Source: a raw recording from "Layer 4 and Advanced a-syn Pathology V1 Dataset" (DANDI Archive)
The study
Alpha-synuclein preformed fibrils, which seed Lewy-like aggregates, were injected into mouse primary visual cortex (V1), and neuronal calcium was imaged there in vivo: in layer 4 at 3-6 months after injection, and in a second mouse line at an advanced stage of pathology.

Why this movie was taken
It is one of many runs collected to follow neuronal activity after injection, and was not chosen for what it shows. Live Scnn1a-Cre:GCaMP8s mouse 1271, 3 months after injection; the file does not say whether it received fibrils or was a control. Spontaneous run, no stimulus stated. Two-photon imaging of GCaMP8s, mainly in layer 4 excitatory neurons; it brightens when they fire and does not label aggregates. Left: fluorescence. Right: same field, dF/F against each pixel's 30th percentile in this clip, 0% (black) to +61% (white); fine speckle is noise, embossed edges are tissue motion. Imaged at 10 Hz, 4 raw frames averaged per movie frame (0.4 s each); 150 frames, 0-59.6 s on the clip's clock, an excerpt (raw frames 246-845 of 3000). Frames rigidly aligned, smoothed; bleaching not corrected. Averaging blurs brief events. Scale not recorded; orientation may be rotated or mirrored.

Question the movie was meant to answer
What spontaneous calcium activity, if any, occurs in labelled V1 neurons at this time point: which cells change, when, and singly or together?

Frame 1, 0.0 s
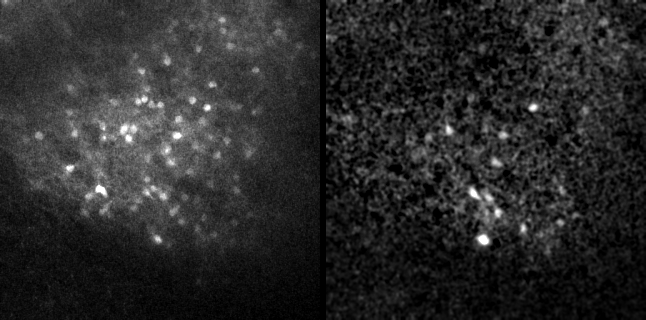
The labelled cells are mainly excitatory layer 4 neurons of mouse V1, which normally receive visual input from the thalamus, excite one another and pass the signal chiefly to layer 2/3. Local inhibitory neurons, unlabelled here, restrain them. Without a stated stimulus they still fire, driven by thalamic and recurrent input that shifts with arousal. Spikes open voltage-gated calcium channels, and GCaMP8s brightens as it binds the entering calcium, then dims over roughly a second or less as calcium is cleared. Alpha-synuclein is a presynaptic protein, so seeded aggregation could alter release or excitability; this mouse's treatment is unknown, so its activity cannot be assigned to pathology.

At this moment a sparse subset is active: about ten somata stand above their own baselines, several in a loose group at one edge of the labelled patch and others scattered singly, while most visible neurons stay near baseline. Resting brightness does not predict this. The brightest soma shows little dF/F rise, probably because it expresses more indicator or holds steadily higher calcium, whereas some moderately bright cells are clearly elevated. The active group may share input, but one 0.4 s average cannot show whether its cells fired together or their decaying signals merely overlap.

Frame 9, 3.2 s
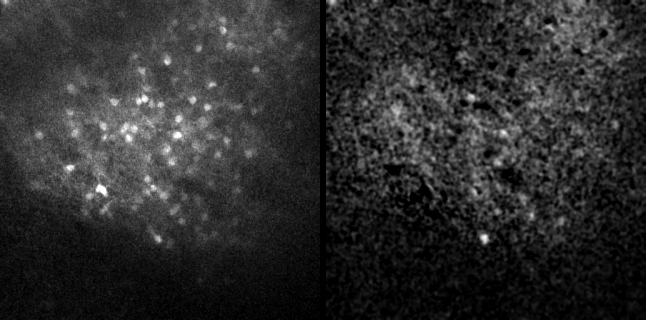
Most of the active cells fall back toward baseline, and at different rates. The loose group near the patch edge loses about half its signal in 1.2-1.6 s, while a right-central soma takes over 2 s to do the same. GCaMP8s responds faster than this, so firing probably tapered off as pumps and exchangers cleared the calcium. The bottom-most soma behaves differently: it stays strongly elevated through 2.8 s and weakens only by 3.2 s, so this cell probably kept firing. A second soma near the patch centre also stays raised throughout. This staggered decline argues against one shared off-switch, though the group's onset was not captured.

A faint, diffuse rise begins at 2.8 s and spreads through the patch by 3.2 s without matching bright somata. It could be calcium in neuropil, the mesh of dendrites and axons, as input increases. The tissue also moves by just under one pixel between 2.8 and 3.2 s, which explains the paired bright and dark edges around some cells and makes small changes in single somata at that step unreliable, but the haze had begun to rise before it.

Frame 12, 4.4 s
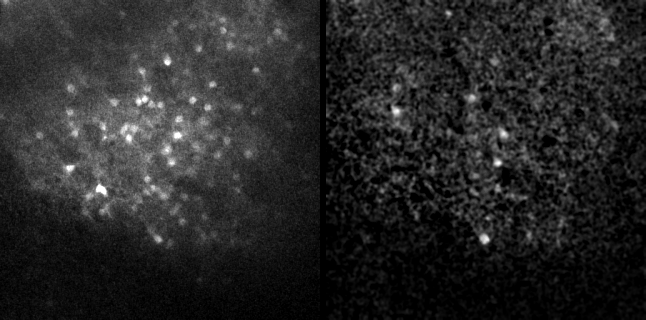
Two neurons fire more strongly while a central pair simply stays active, and the diffuse rise recedes. A soma at the left of the patch, climbing since before 3.2 s, is clearest around 3.6 s, and an upper-central one strengthens at the same time; both ease only slightly by 4.4 s, so they probably keep firing. Two nearby somata near the centre look faint at 3.2 s and clear at 4.0 s, but both were raised before then, and the tissue moved by just under one pixel at 3.2 s. Allowing for that displacement they change little, so this is continuing activity rather than a new paired burst. The bottom-most soma also stays elevated, so its weakening at 3.2 s was not an end to activity; repeated firing probably keeps its calcium high.

The diffuse signal remains at 3.6 s and is back to its earlier level by 4.4 s, while these somata stay raised. A brief increase in neuropil input would do this, and it evidently drove few extra cells to fire. Dark patches beside several cells mark the tissue displacement.

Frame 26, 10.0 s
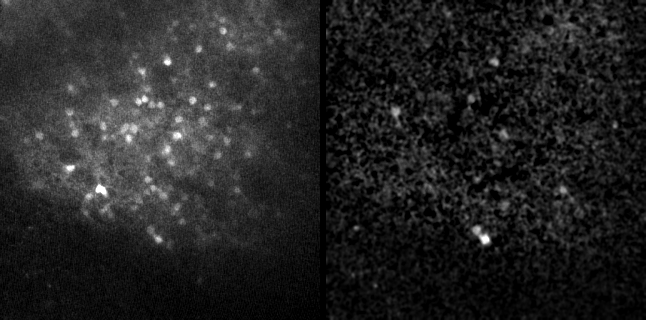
Sparse activity continues, with different cells following different time courses. One of the central pair loses about half its signal by 5.2 s, as expected when firing slows and calcium is cleared, while the other fades gradually over several seconds. The upper-central soma persists, is strongest around 8.0-9.2 s, and falls by 10.0 s; renewed firing probably rebuilt its calcium. A soma above it climbs over the same seconds but keeps most of its signal at 10.0 s, so the two may share input without being locked together. The left soma stays raised throughout.

The bottom-most soma stays elevated, though not evenly, which suggests sustained firing with varying strength. Its immediate neighbour is raised at 7.2 s, weaker at 8.0 s, and strongest at 9.2 s, so these two are not locked together either. A rise along the brightest soma's upper edge lasts from 8.0 to 8.8 s and continues into a thin line leaving the cell. Calcium entering a dendrite there is possible, although a small movement could also outline a cell this bright. No population-wide event appears.

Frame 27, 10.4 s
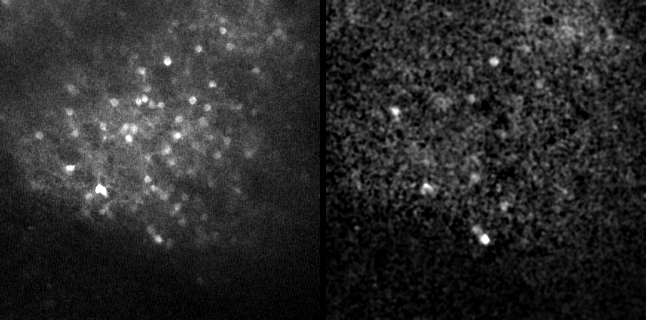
The labelled network shows a weak, broad rise within 0.4 s rather than a strong population burst. Diffuse fluorescence lifts by about 5% across the patch, with no matching recruitment of most somata. Increased thalamic or recurrent input could raise calcium in the dendrites and axons of the neuropil, a signal known in V1 to be coherent over at least 200 micrometres (PMC5519560). The tissue does not shift sideways and the cell bodies look no sharper or more blurred, so movement explains the rise less well, though a very small focus change is not excluded. The brightest soma now has a clear rise, shaped as a crescent along its upper edge. In still tissue, a real calcium rise is likelier there than displacement.

The somata do not change together. Those at the left and top of the patch, already raised, brighten, and a lower-central one becomes faintly visible, while a central and a right-hand soma fade. Mixed changes fit separate firing and calcium clearance. The bottom-most soma stays strongly elevated as its neighbour weakens, again showing that their signals are not locked together.

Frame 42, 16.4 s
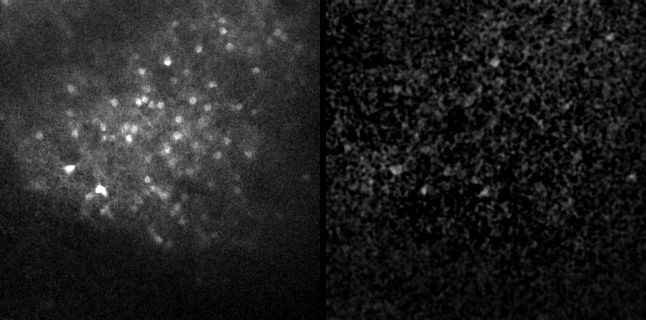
The network shifts from patchy activity to near quiet, most abruptly between 16.0 and 16.4 s. Before that, individual neurons follow separate courses: the left soma loses most of its signal by 10.8 s, the top one weakens by about half by 12.0 s but stays raised, and a soma in the upper left-centre peaks at 13.6-14.0 s, then dims. The brightest soma fills with signal by 11.6 s, stays near its peak to 13.6 s, and then weakens in steps, as expected of a neuron that fires strongly for about two seconds.

The bottom-most soma and its neighbour are both bright at 13.6 s, weaken by 14.4 s and are near baseline at 16.4 s. The long elevation therefore ends, as expected if sustained firing stopped and calcium was cleared. The diffuse signal, high at 10.8 s and again at 12.4 s, drops by more than half between 16.0 and 16.4 s. The tissue does not move at that step, so reduced thalamic or recurrent drive, perhaps with lower arousal, is the likelier reason that somata and neuropil quiet together.

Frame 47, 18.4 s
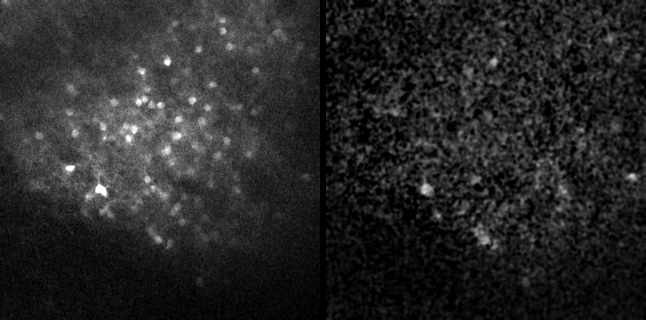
The network stays quiet until about 17.2 s, its lowest point in this interval, then resumes sparse firing in different cells at different times. A right-central soma brightens at 17.6 s and has lost about half its signal by 18.0 s, so it probably fired a brief burst whose calcium was cleared quickly. The bottom-most soma and its neighbours at the lower edge, quiet for only a second or two, instead build from 17.6 to 18.4 s, suggesting that the cell that was active for so long earlier is firing again. An isolated soma beyond the right of the patch is also clear by 18.4 s.

The brightest soma shows only a thin edge signal at 17.2 s but fills by 18.4 s, which supports real activity. An upper-central soma remains modestly raised throughout, though weakest near 17.2 s, so the quiet was never complete.

Diffuse signal returns from 17.6 s without recruiting most somata. Renewed thalamic or recurrent input to the neuropil could explain this, and a small focus shift is a less likely alternative.

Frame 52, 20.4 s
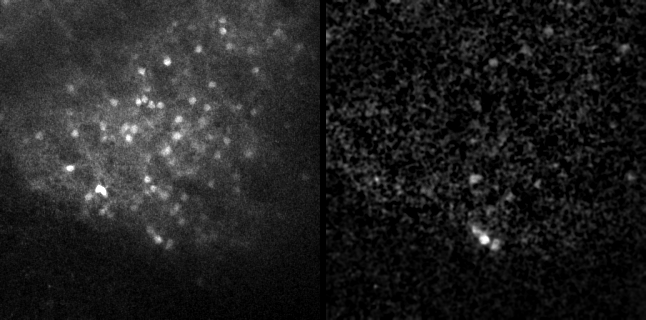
Activity narrows to a small cluster of neurons at the lower edge of the patch, while other cells end brief events. The cluster is at least three somata: the bottom-most one in the middle, its earlier neighbour on the inner side, and a third on the outer side. The middle one brightens first, at 18.8 s, the inner one is strong at 19.2 s, and the outer one peaks at 19.6 s. The middle soma is still strong at 20.4 s as the outer one weakens, so it probably keeps firing, as it did for many seconds earlier. Neighbours peaking in turn could share thalamic or recurrent input, but this order, seen once, does not show activity passing between them.

The brightest soma and a lower-central cell instead peak together at 18.8 s, when the diffuse signal is also high. Both then decline, the brightest soma to a low level by 20.0 s and the lower-central cell more slowly, as expected when a short burst ends and calcium is cleared. Diffuse signal falls after 19.2 s while the lower-edge cluster stays bright, so this is not a uniform loss of focus.

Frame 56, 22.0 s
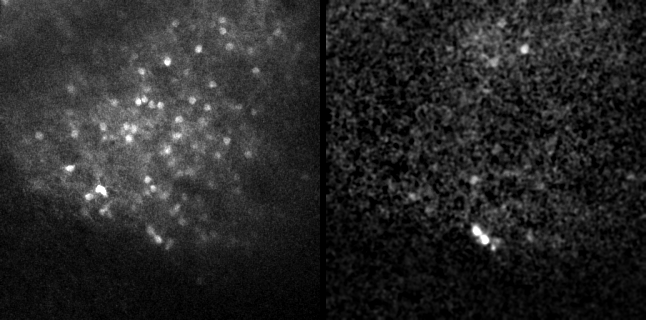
The lower-edge neurons fire again after a lull, now with a different balance among them. All three dim by 20.8 s and stay weaker at 21.2 s. The inner and middle somata then brighten together from 21.6 s and are strongest at 22.0 s, while the outer one stays weak. A new burst in two of the three could reflect shared thalamic or recurrent input that fails to drive the third, but slight movement could alter their relative signals.

Far from them, two upper somata become active over much the same period. The upper-central one peaks around 21.6 s and weakens by 22.0 s, while its neighbour keeps building, probably through continued firing. A faint local haze around them at 22.0 s may be active neuropil. Most other somata stay near baseline, so these overlapping events do not make a population burst.

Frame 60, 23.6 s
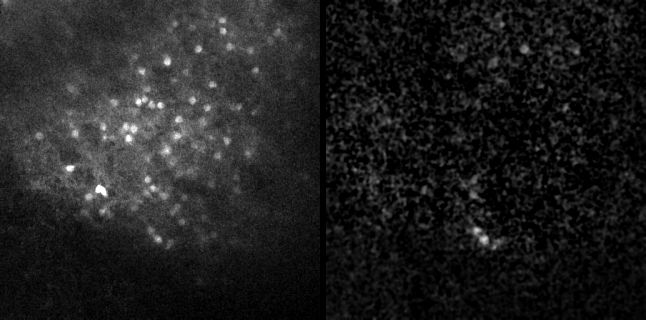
The network passes through a weak, broad rise and then quiets, while the lower-edge pair outlasts both the rise and most of the fall. Diffuse signal spreads across the upper and right patch to a peak at 22.8 s, then drops to a low level by 23.6 s, with few somata recruited. Brief thalamic or recurrent input to the neuropil could produce this, but the broad rise and fall could also come partly from a focus shift.

A central soma appears as haze at 22.4 s, is clearest at 22.8 s and is gone by 23.6 s, which fits a short burst. Two somata at the upper right also rise at 22.8 s, and only the outer one remains faintly visible. The upper neuron that was building at 22.0 s dims from 22.8 s, so its firing probably slowed or stopped.

The inner and middle lower-edge neurons stay strong until 23.2 s, then weaken together as the outer one remains faint. Repeated firing followed by calcium clearance explains this well; their shared timing again suggests common input without proving it.

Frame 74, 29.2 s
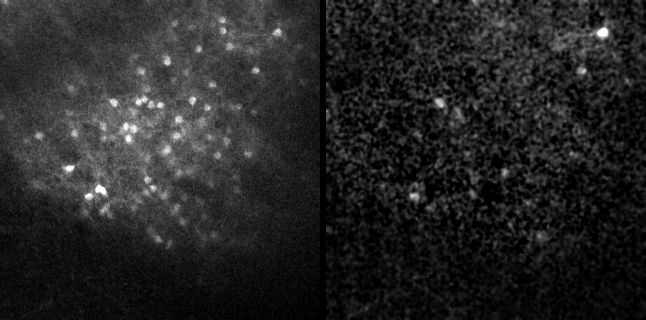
Sparse firing moves to other neurons as the lower-edge cluster ends its episode, already weak at 24.4 s and near baseline by 25.6 s. A lower-central soma then takes over: it is modest at 25.6 s, strong at 26.4 and 27.2 s, weaker at 28.4 s and nearly gone at 29.2 s. That course fits repeated firing followed by calcium clearance. Short rises overlap it in an upper-central row of somata at 25.6 s and in a lower-right cell at 26.4-27.2 s, but none tracks it closely.

By 29.2 s an upper-right soma, not evident at 28.4 s, is the most strongly elevated cell, probably after a vigorous burst. A thin process runs inward from it, faintly raised in dF/F, so calcium may also have entered a dendrite or axon. A right-hand soma and one beside the brightest soma also appear, while a left-central one strengthens. Broad diffuse signal returns with them, which suggests renewed neuropil input, though a focus shift could both add haze and reveal the process.

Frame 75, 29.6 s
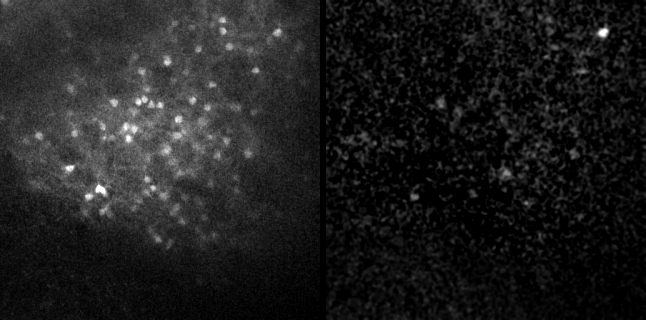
The broad rise collapses within 0.4 s, while the upper-right soma stays strongly elevated. That cell is at the top of the dF/F scale, so a modest decline would be hidden, but either continued firing or calcium left from a large burst could keep it there. Its thin process fades almost completely. Thin neurites can clear calcium faster than a soma because they have more membrane per unit volume, which would dim the process in just this way. Nearby cell bodies keep their position and outline, so nothing requires a focus shift, though a very small one could contribute.

Other neurons dim with the diffuse signal: the left-central soma and the one beside the brightest soma weaken, and the right-hand soma shrinks to a faint streak. A central soma instead persists and becomes slightly broader, and a right-central one is faintly raised. These exceptions argue against a uniform optical loss, and fit reduced shared input with a few cells still active.

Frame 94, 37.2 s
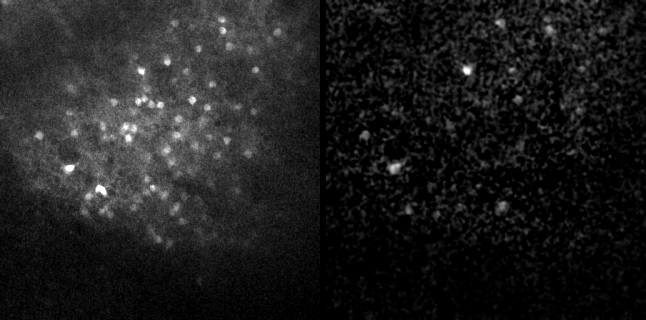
The network falls into a deep lull at 33.6 s, then resumes firing in a few different cells. The upper-right soma weakens by 30.8 s and is faint by 32.4 s, as expected when a large burst ends and its calcium is cleared. Almost no soma stands out at 33.6 s.

A bright-at-rest soma at the left edge, modestly raised at 32.0 s, is strong at 34.8 s, peaks at 36.0 s and is weaker by 37.2 s. An upper-central soma is strong from 36.0 to 37.2 s. Top-edge somata are raised from 34.4 s, the upper-right soma fires again, more weakly, from 35.2 to 36.8 s, and a lower-central one is modestly raised over much the same time. These offset courses suggest separate bursts rather than one shared event.

Diffuse signal also returns, mainly in the upper patch, perhaps from renewed thalamic or recurrent input. The tissue slides by about half a pixel between 33.6 and 34.8 s, which can account for the dark pocket beside the left soma and makes the oblique beaded line at 34.8 s more likely a displaced tissue edge than an active neurite.

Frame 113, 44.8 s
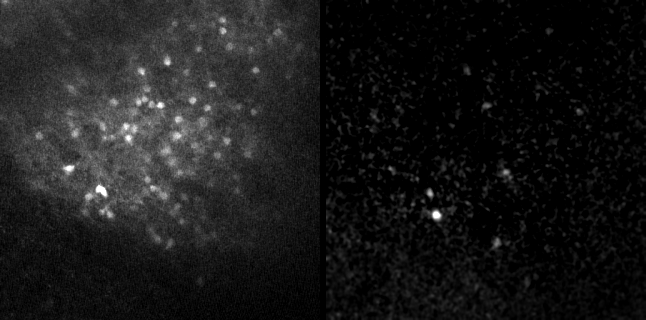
The network lets one set of bursts subside, then produces a strong local event around the brightest soma while most other cells go quiet. The left-edge and upper-central somata weaken through 39.6 s, although the upper-central one briefly strengthens again at 43.6 s. A right-hand soma bursts at 37.6-38.4 s and again, more strongly, at 41.6-42.4 s. A central soma rises unevenly from 40.0 s to a peak at 42.4-42.8 s, overlapping the second of these bursts. The overlap could reflect common input or chance.

At 42.4 s an uneven glow surrounds the brightest soma. At 43.6 s a neighbour just below it goes from weak to the top of the scale within 0.4 s, the brightest soma is raised as well, and thin curved processes stand out beside them, also in the fluorescence. Vigorous firing with calcium entering dendrites is a likely cause, though a local focus shift could help reveal them. By 44.8 s the processes are gone and the brightest soma is weaker, while the neighbour stays strong, probably through continued firing.

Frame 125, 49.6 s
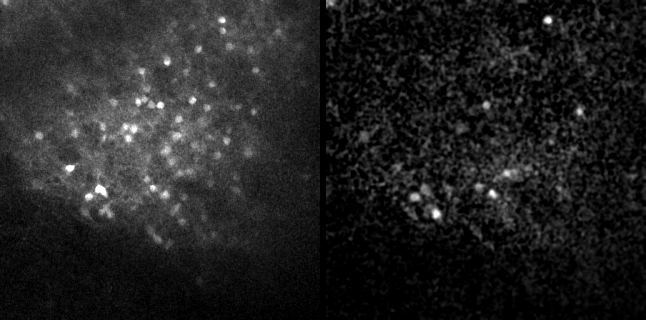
The neighbour below the brightest soma stays strongly elevated throughout, apart from a slight weakening at 47.2 s. That makes at least 6 s since 43.6 s, too long for one brief burst to explain easily, so it probably keeps firing. The brightest soma itself is only modestly raised.

Other neurons fire in two loose episodes around a lull. An upper-central soma is strong from 45.2 s and peaks at 46.0 s, when a few cells near it also rise. These weaken by 47.2 s as diffuse signal falls, so lower shared input could contribute. At 48.4-48.8 s more cells are active at once: the upper-central soma fires again, a lower-central one lights up within local haze, the bottom-most soma rises briefly, the cell beside the brightest one appears, and a top-edge soma goes from faint to very bright within 0.8 s, a vigorous burst. A right-central soma is clear only then. A right-hand soma instead strengthens through the lull, which argues against a uniform optical change.

At 49.6 s the soma beside the brightest one strengthens again while diffuse signal spreads, perhaps renewed neuropil input.

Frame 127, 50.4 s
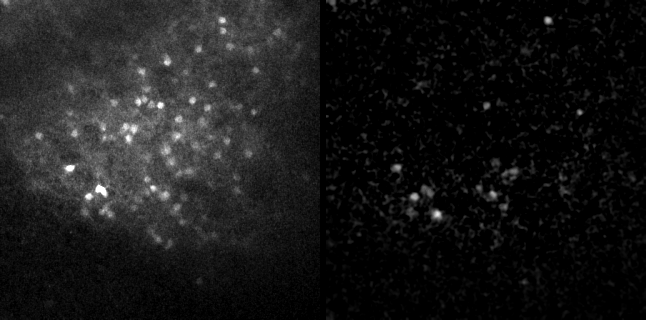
The diffuse signal collapses, mostly between 50.0 and 50.4 s, while a subset of neurons near the brightest soma stays active. Weaker thalamic or recurrent input to the neuropil could cause this, though a small focus shift could also dim haze so quickly. The neighbour below the brightest soma and the cell beside it remain clearly elevated, so the loss is not uniform and those cells probably keep firing.

The bright-at-rest left-edge soma, at baseline at 49.6 s, is very strongly raised at 50.0 s and much weaker by 50.4 s. A short burst followed by rapid calcium clearance fits, since the whole cell body fills; the small spur on it could be a dendrite or slight movement.

Elsewhere the top-edge and lower-central somata dim, as expected when bursts end. The right-hand soma drops almost at once by 50.0 s, then is only faint, while the upper-central one fades more slowly. These different courses suggest that individual firing is ending at different times within a broader lull.

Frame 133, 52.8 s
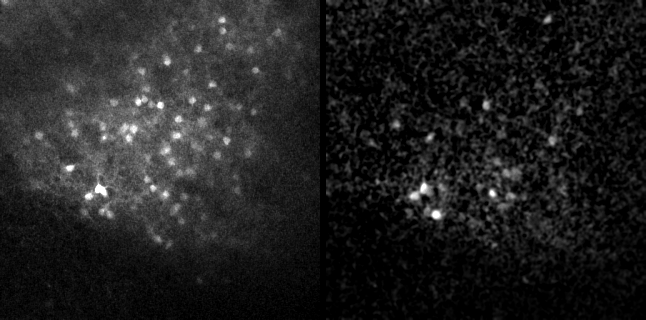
The network passes through a lull near 51.2 s, then firing resumes in several neurons at different times. The left-edge soma returns to baseline, and the brightest soma and the cell beside it become faint. The neighbour below them weakens but never drops out, then is very strong again from 52.0 s, so it probably slowed its firing rather than stopping.

The lower-central soma recovers earlier, from 51.6 s, and is strongest at 52.0-52.4 s. Diffuse signal gathers around it at 52.0 s and is widespread by 52.8 s, perhaps renewed thalamic or recurrent input to the neuropil. The brightest soma and the cell beside it rise only at 52.4-52.8 s, as does the upper-central one, while the top-edge soma peaks around 52.0-52.4 s and then weakens.

At 52.8 s the brightest soma shows a pointed upper end, and fine processes around it are clearer in the fluorescence, as at 43.6 s. Calcium entering its proximal dendrites could explain this repeat, but a small focus shift could also expose them.

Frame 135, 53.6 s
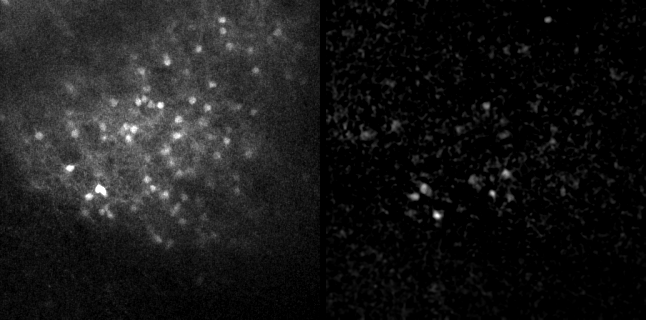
The diffuse signal drains away over 0.8 s, mostly after 53.2 s, while the group around the brightest soma dims but stays active. Weaker thalamic or recurrent input could quiet the neuropil and these neurons together. The brightest soma, the cell beside it and the neighbour below all weaken, yet each remains above baseline at 53.6 s, so firing probably slowed, or residual calcium is still being cleared.

The brightest soma loses its pointed upper end in dF/F by 53.2 s, and the fine processes around it fade in the fluorescence. Dendrites clearing calcium faster than the cell body would do this. Cell outlines across the field keep their sharpness, so a general focus shift is unlikely, though a local one is possible.

Other cells follow different courses. The lower-central, upper-central and top-edge somata fade, a central one is raised mainly at 52.8-53.2 s, and a soma just above the lower-central one holds its level while the haze around it drains, so it stands out as a clear cell body by 53.6 s. It probably keeps firing as its neighbours slow.

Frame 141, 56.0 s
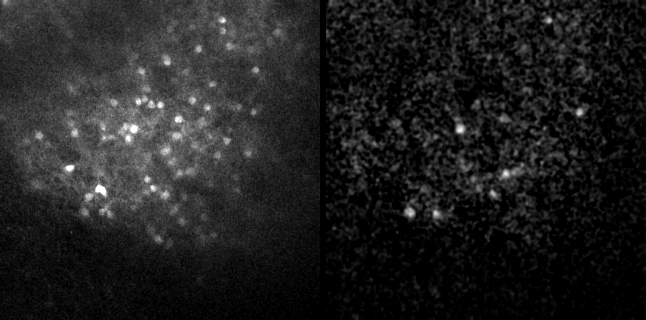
The network reaches a brief lull at 54.0-54.4 s, then firing passes to other neurons as diffuse signal rebuilds. In the group around the brightest soma, that cell dims to near baseline by 54.8 s and the one beside it fades more slowly, to near baseline by 56.0 s, as expected when firing stops and calcium is cleared. A soma on the group's outer edge, faint at 53.6 s, instead becomes very bright at 54.8-55.6 s, then weakens by 56.0 s. Its elongated shape could include a proximal dendrite or slight movement. The neighbour below the brightest soma stays raised throughout, though weaker.

Thin processes reappear near this group at 54.0 s with diffuse signal almost absent, so they do not depend on haze. Local movement could still expose them.

A central soma builds from 55.2 s to strong by 56.0 s, the lower-central one recovers unevenly, and a right-hand one appears only at 56.0 s, while the upper-central one fades after a brief rise at 55.2 s. The returning diffuse signal may be renewed neuropil input.

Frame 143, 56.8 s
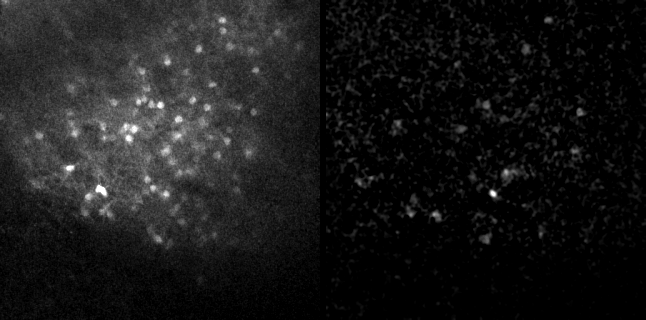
The diffuse signal drains away over 0.8 s while one lower-central neuron fires hard, so activity narrows sharply. That soma is only modestly raised at 56.0 s, becomes very bright by 56.4 s and stays so at 56.8 s, also brightening in the fluorescence. A vigorous burst fits this best, because a general loss of focus would not brighten one compact cell body as the surrounding signal falls.

The soma just above it is active too, but weaker and more diffuse. A faint strand runs between the two at 56.4 s and is gone by 56.8 s. It could be an active neurite or local neuropil, and does not show that the cells are connected.

Other bursts end: the central soma drops in two steps to a faint remnant, and the outer-edge soma and the neighbour below the brightest soma both weaken, as expected when firing slows and calcium is cleared. Weaker thalamic or recurrent input could underlie the wider decline, though a focus shift may contribute. A lower-edge soma rises faintly.

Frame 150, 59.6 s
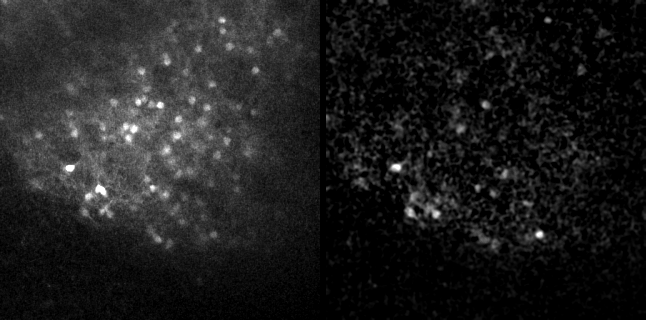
The network sinks into another lull at 57.6-58.4 s, then ends the clip with firing concentrated in a few neurons as diffuse signal returns. The lower-central soma fades through 58.4 s, as expected when a burst ends and calcium is cleared, then recovers modestly until 59.2 s with the soma just above it. The top-edge soma peaks at 59.2 s and weakens by 59.6 s.

The left-edge soma rises from 59.2 s and is very bright at 59.6 s, while a lower-right cell goes from diffuse to strong in the last 0.4 s; both probably fired vigorously. Near the brightest soma, the neighbour below recovers from 58.8 s and the outer-edge soma is clear by 59.6 s, within local haze. Renewed thalamic or recurrent input could drive somata and neuropil together, though a focus shift may contribute to the haze.

Over the minute, neurons fire singly or in small, loosely overlapping groups, with no clear population-wide burst. Without the treatment, this pattern cannot be attributed to pathology.

